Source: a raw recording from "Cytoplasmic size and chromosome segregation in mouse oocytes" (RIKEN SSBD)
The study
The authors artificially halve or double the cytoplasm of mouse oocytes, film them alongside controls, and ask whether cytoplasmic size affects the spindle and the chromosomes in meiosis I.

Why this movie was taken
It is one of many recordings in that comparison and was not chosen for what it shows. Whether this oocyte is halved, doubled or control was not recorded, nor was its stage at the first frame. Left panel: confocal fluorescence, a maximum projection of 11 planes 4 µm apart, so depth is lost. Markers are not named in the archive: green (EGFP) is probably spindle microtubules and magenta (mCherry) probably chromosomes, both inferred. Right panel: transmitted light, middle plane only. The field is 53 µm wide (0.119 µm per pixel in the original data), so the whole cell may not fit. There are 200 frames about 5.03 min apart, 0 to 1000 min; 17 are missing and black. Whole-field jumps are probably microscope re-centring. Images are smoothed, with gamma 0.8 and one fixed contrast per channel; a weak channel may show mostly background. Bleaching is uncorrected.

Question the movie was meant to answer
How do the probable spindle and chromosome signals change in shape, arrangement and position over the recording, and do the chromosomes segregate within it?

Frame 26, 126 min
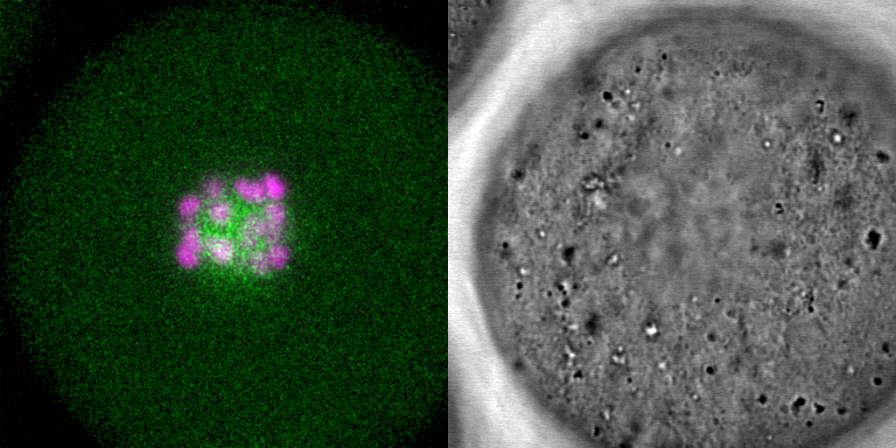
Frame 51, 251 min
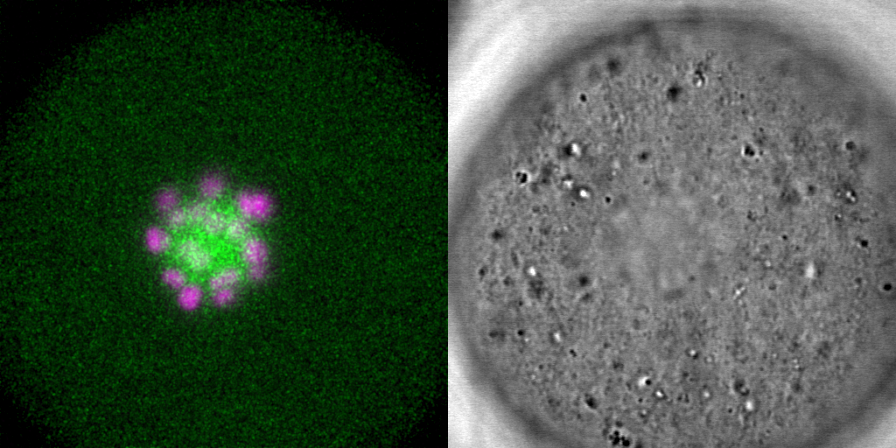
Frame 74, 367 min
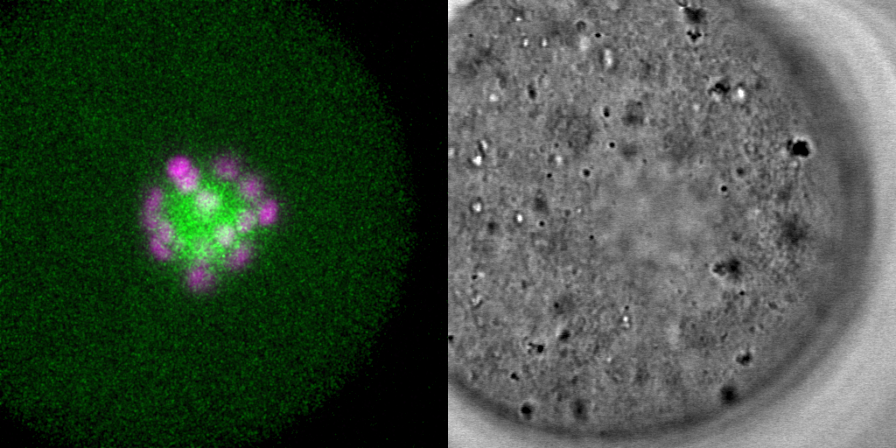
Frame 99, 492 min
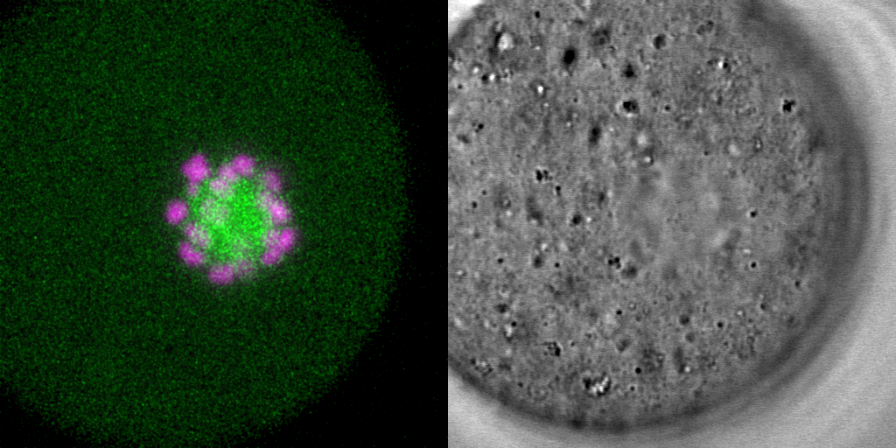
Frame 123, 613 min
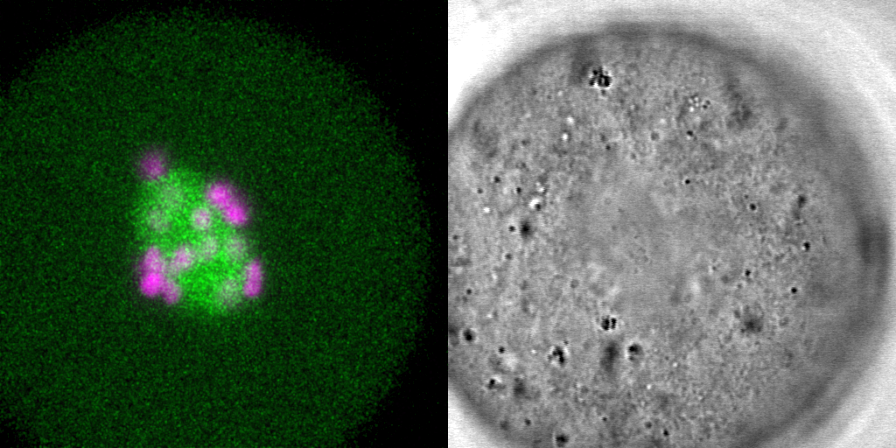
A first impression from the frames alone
A round spindle held for nearly 8 h becomes elongated within about 30 min, 60-70 min before anaphase. Seen: the microtubule body stays about 12-13 µm and round from 126 to 598 min, is tapered at 613 min and about 25 µm long by 628 min, with little change in width. Two readings compete. Real stretching at constant width would roughly double the body's volume in minutes, which favours an end-on spindle tipping into view. However, once elongated, the axis swings about 100° in roughly an hour, so it is odd that an end-on spindle would stay end-on for 8 h. If stretching is real, bipolarization is a late, switch-like step shortly before anaphase, leaving little time for biorientation and perhaps explaining the missing plate.

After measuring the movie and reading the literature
Round egg spindle abruptly lengthens after eight hours
In one small mouse egg cell the spindle, which separates chromosomes, looked round for about eight hours, then doubled in apparent length in half an hour, and the chromosomes were pulled apart about 70 minutes later without having lined up.

The test that would settle this, depth of the spindle in the raw stacks, cannot be run: the movie is a maximum projection, and projection alone could turn an end-on spindle into a ball. What is seen is a change in outline; that the spindle truly stretched is inferred, and the cause is untested.

Mouse oocyte spindles begin as a microtubule ball without poles and become bipolar over hours, at 3.4 ± 1.3 h after nuclear envelope breakdown in one set of controls. Here breakdown is at about 22 min, yet the microtubule outline stays round, aspect ratio 1.06 ± 0.03, from 111 to 604 min. It lengthens from 14.8 to 25.9 µm between 604 and 629 min, with a slight start by 570-585 min. Chromosomes separate at about 699 min without forming a plate. This was seen in 1 of 4 oocytes; in the other 3 the longest round runs were 212, 35 and 21 min and the fastest growth 3-7 µm in 30 min.

Stretching is my preferred reading at about 70%. Microtubule intensity in the core falls from about 130-144 to 109 and then 88-106, as diluted material would, while chromosome signal does not dim at the switch. Two of three hand-linked chromosomes, those at the ends of the new axis, move outward. An end-on spindle would have had to stay within about 16° of vertical for 8 h and then swing 110° in 75 min.

Several measurements go the other way. Lengthening in other movies is not accompanied by thinning, so that signature is not validated. The chromosome spread across the axis stays constant during frames 120-124, as tipping predicts. Tipping at 2.8° per min would reproduce the length series. Estimated microtubule amount rises by 15-50%, so it is not strictly conserved. Rotation keeps about 20% and a mixture about 10%.

The further claim, that lateness explains the missing plate, is not supported: another oocyte was elongated for over 3 h and also entered anaphase with scattered chromosomes.

Delayed bipolarization with misalignment is already reported, nearest in PMC7253481 after Prc1 depletion, and also with reduced KIF11, MPS1 inhibition or poor MTOC fragmentation. What remains new is one oocyte's unusually long round phase and abrupt end. The cell is small, 53-60 µm, but its treatment is unrecorded and the source paper could not be read.

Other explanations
Rotation of an already long, end-on spindle: about 20%. For: hidden depth, near-constant width, constant transverse chromosome spread during frames 120-124, length series that fits steady tipping. Against: thinning of microtubule intensity, end chromosomes moving outward, 8 h of unbroken roundness followed by free swinging. A 25 µm axial extent before 598 min would prove it.
Mixture, partial elongation hidden by tilt plus further stretching: about 10%; would make the switch look more abrupt than it was.
New microtubule growth with stretching: compatible with the +15 to +50% material estimate; not separable.
Early anaphase-type elongation: under 5%; length then holds or shortens (25.9 to 23 µm) for 70 min.
Display, bleaching or focus artefact for the outline change itself: under 2%.

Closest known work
PMC7253481 (opened), nearest: mouse oocytes with EGFP-Map4 and H2B-mCherry; controls make repeated attempts from an apolar or multipolar mass to a stable bipolar spindle at 3.4 ± 1.3 h; Prc1 depletion delays bipolarization, raises misalignment and delays anaphase. Same: ball to bipolar, delay with misalignment. Differs: there in 3D and perturbed; here projection only, AR passes 1.2 about 9.7 h after NEBD.
PMC12457643 (opened): spherical spindle gradually elongates; reduced KIF11 impairs this and delays or blocks anaphase. Differs: genetic cause, gradual controls.
PMC12214816 (opened): scores AR<1.2 as delayed; MPS1 inhibition delays bipolarization, which then depends on stable attachments. Drug-treated.
PMC4501430 (opened): failed MTOC fragmentation, rarely in controls, gives transient monopolar spindles; with PLK1 inhibition bipolar assembly is delayed. Loosely like the early single focus here.
PMC5716262, reduced-volume oocytes: tried, not open, so untested.
Left as new: only the length of the round phase and abruptness in one oocyte.

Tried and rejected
Automatic chromosome linking with affine fit found no stretch even at frames 122-126, where lengthening is obvious; it failed its positive case and was discarded, leaving only 3 hand-linked chromosomes.
Chromosome spot spread across the axis (4.47 to 3.83 µm) looked like narrowing but the intensity-weighted version does not support it; dropped as evidence.
Core density as a marker of stretching was checked in other movies and did not validate; kept at reduced weight.
Multiple-of-background thresholds across movies were unreliable and replaced by a fraction of peak.
Search for out-of-plane tumbling in the round phase was inconclusive.
Circle fits to other2 were unreliable.

